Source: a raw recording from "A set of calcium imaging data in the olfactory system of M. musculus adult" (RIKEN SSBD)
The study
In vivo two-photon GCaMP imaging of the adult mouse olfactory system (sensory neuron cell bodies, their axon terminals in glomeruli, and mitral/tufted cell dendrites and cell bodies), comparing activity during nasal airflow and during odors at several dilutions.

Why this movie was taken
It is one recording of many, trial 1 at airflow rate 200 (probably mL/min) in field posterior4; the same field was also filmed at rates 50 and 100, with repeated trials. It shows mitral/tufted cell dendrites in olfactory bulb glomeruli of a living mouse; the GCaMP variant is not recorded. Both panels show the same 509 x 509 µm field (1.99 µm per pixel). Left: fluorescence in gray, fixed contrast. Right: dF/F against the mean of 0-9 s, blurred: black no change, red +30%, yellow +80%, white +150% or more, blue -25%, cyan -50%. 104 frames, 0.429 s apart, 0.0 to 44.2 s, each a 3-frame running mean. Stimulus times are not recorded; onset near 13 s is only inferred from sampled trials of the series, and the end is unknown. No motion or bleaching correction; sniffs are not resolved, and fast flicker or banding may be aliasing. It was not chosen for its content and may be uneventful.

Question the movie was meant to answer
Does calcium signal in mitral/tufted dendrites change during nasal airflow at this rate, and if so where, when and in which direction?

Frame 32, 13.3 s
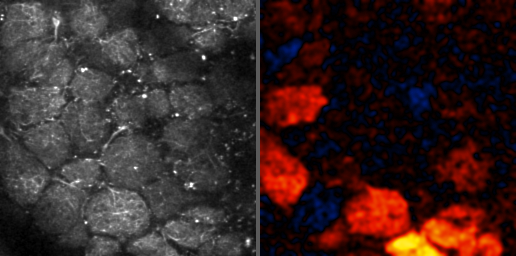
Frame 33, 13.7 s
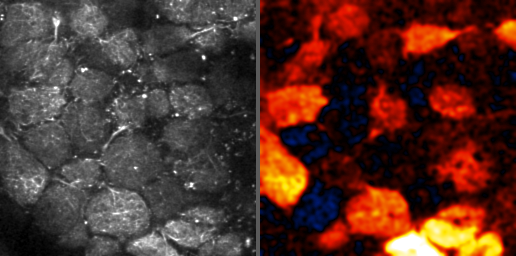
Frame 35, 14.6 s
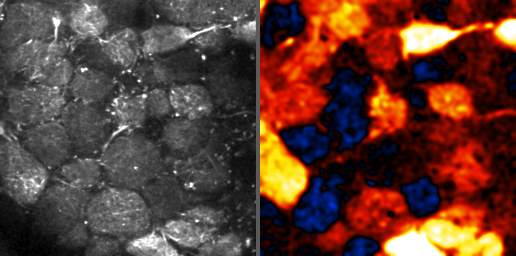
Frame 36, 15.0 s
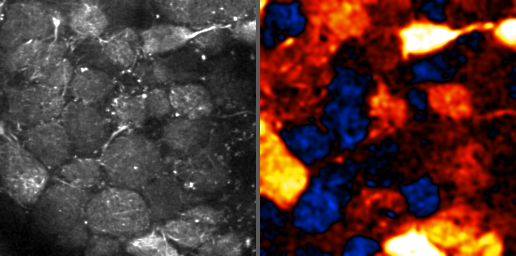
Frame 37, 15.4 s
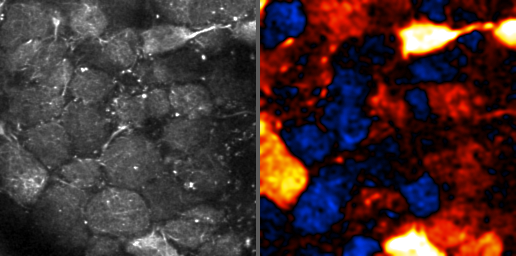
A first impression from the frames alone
One glomerulus passes through three spatial modes: whole-tuft onset burst, branch-restricted sustained phase, then a whole-tuft late rise. In the frames, the oval glomerulus fills evenly at 13.3-13.7 s. From 17.6 to 23.6 s its excitation follows a branching trunk and a central strand, with weak surrounding neuropil. From about 28.8 to 34 s it fills evenly again, to roughly +34% (notes). It is established that one glomerulus holds tufts of several sister mitral, middle tufted and external tufted cells with different inhibition and response timing. The inference is that sustained airflow drive reaches only one or a few principal cells, while the onset and the late rise involve most of them. If so, the glomerulus is not a single functional unit on these time scales. A focus shift could sharpen branches, but the branch phase waxes and wanes with the lower-edge glomerulus, which a slow focus shift would not explain.

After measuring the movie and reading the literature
Strong airflow restricts one glomerulus's response to branches
In one smell-processing module of one living mouse's brain, strong nasal airflow first excited the whole module and then kept only some dendrite branches active while the rest returned close to its resting level, in 4 of 4 trials; in the single trial viewed at the weakest airflow the whole module stayed active.

A glomerulus collects sensory axons of one receptor type and the tufts of a few dozen mitral and tufted cells. The first reader saw one oval glomerulus light up evenly, then along branches, then evenly again, and inferred that sustained airflow reaches only some of its cells.

The pattern is real in that one glomerulus, in 4 of 4 rate-200 trials. With masks drawn from other trials, branches in the main movie rise 74, 56 and 43% in the three phases and the neuropil between them 46, 9 and 43%. Brightness-matched pixels behave like the neuropil. Masks from the pre-airflow period give no split. It is better described as two components that overlap at onset. The branch map repeats between rate-200 trials (r=0.89), is partly present in one rate-100 trial and absent in one rate-50 trial.

Several results speak against wider claims. Only 1 of 11 sampled glomeruli splits cleanly, a second partly. Texture in static areas falls while the split is present, giving correlations of -0.49 to -0.69 over rate-200 trials and -0.88 at rate 100; this partly meets the first reader's own refutation test. I still doubt focus as the cause: within the sustained phase the relation has the wrong sign, and an equal texture drop accompanies splits of 50 points at rate 200 and -3 at rate 50. Active suppression of the unlit tuft is not shown: raw neuropil stays at 0 to +9%, 3% of pixels fall below baseline in all trials, and the leak correction that suggests suppression has a slope that changes with rate.

The late rise begins after a drop at 24.0 s in the oval and lower-edge glomeruli, so it probably follows the end of airflow, but no airflow record exists and two other glomeruli fall at scattered times.

The cause is untested. I favour differently responding principal cells within one glomerulus (about 60%). Shunted fine tufts of the same cells are a live rival (25%), supported by fast fluctuations shared by trunk and neuropil. Tracing or sparse labelling, a z-stack and an airflow trace are needed.

The record has no paper, and the probable source was not openly readable. The nearest opened paper, PMC5890244, shows that sister cells share an early burst to a strong odour and then diverge; PMC6597857 shows differing timing among sister tufted cells. What is left as new is a repeatable, apparently flow-dependent branch-versus-rest split seen inside one glomerulus.

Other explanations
1) Compartments of the same cells: thick dendrites stay active while fine tufts are shunted. For: sustained signal lies on thick processes; trunk and neuropil fast fluctuations covary. Against: brightness-matched non-branch pixels also fall near baseline, and branch and neuropil move together at rates 100 and 50 (r=0.99, 0.98), though flow-dependent shunting could still do it. About 25%.
2) Focus or tissue displacement by airflow. FOR, and it matches part of the first reader's refutation test: texture of non-responding areas drops when the split appears, so over the whole trial split and focus measure correlate -0.49, -0.55, -0.55, -0.69 at rate 200 and -0.88 at rate 100; the sustained texture slope is lowest in the main movie (0.89) and 0.92 in 200_4, lower than 0.95-0.97 in the rate 100 and 50 trials; bright-spot contrast falls to 0.90-0.91 in the main movie. AGAINST: within the sustained phase the correlation is 0.06 to 0.43, the wrong sign; equal drops (0.967 in 200_2 and in 50_2) go with splits of 50 and -3 points; texture falls, i.e. blurs, rather than sharpens; 200_2 and 200_3 keep bright-spot contrast at 1.02-1.03; the sustained map follows resting texture less at rate 200 (r=0.28-0.33) than at 50 (0.62). A small displacement during flow is likely; it is unlikely to make a 47-52 point split. About 7%.
3) Branches of a cell of another glomerulus crossing in z. For: trunk enters from the top border; one plane only. Against: side branches ramify within the oval outline and join onset and late rise. About 6%.
4) Another labelled process type; untestable here. About 2%.

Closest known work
Nearest opened: PMC5890244 (opened), Arneodo et al. 2018. Same: sister mitral/tufted cells of one glomerulus respond with diverse, concentration-dependent excitation and inhibition; the strongest ligand evokes a stereotyped early burst, then diversity. Differs: odours, single-unit spikes, awake, no airflow series, no dendrite map. Left as new: a repeatable branch-versus-rest split inside one imaged glomerulus under nasal airflow at rate 200, missing in the one rate-50 trial.
PMC6597857 (opened): sister superficial tufted cells of one glomerulus differ in inhalation-linked timing by two-photon imaging. Differs: somata, odorant inhalations.
PMC8059884 (opened): M/T suppression nearly always accompanied by reduced glutamate input; whole glomeruli. Passages read give no within-glomerulus split.
PMC11908152 (opened), preprint: stronger odour drives more suppression in subsets of M/T glomeruli; whole glomeruli.
PMC3027679 (opened): in rats nasal flow rate changes M/T activity, with deodorised air also tested; single units.
PMC13116878 (opened): cites airflow responses of sensory axons in about 50% of glomeruli.
PMC6175855 (opened): few mitral cells respond to light activation of one glomerulus.
PMC3610170 (opened): M/T glomerular imaging; offset responses from sniff bursts. Only passages, not whole papers, were read.

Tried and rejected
Projection, averaging and excerpting: the movie is a single optical plane, not a projection, so overlap in z remains possible. The 3-frame running mean blurs about 1.3 s in time but cannot make a spatial split lasting 6 s; it does smear the onset. dF/F colours and their blur were not used. Gamma variants, repeated frames and saturation do not explain it; slow peaks near 17, 20 and 23 s may be aliased sniffs and were not used as evidence. Held-out and pre-airflow null masks reject selection.
Generality rejected: of 11 sampled glomeruli, 1 (the oval) shows a clean split, branch/neuropil r=0.09-0.30; 1 (left, at 35,103) is partial, r=0.57-0.78; 9 have trial-mean r of at least 0.91.
Withdrawn from the first version: that the rest is suppressed, and that focus texture changes 'equally' at all rates. A check failed, a check gave no output, a check opened an unrelated paper.

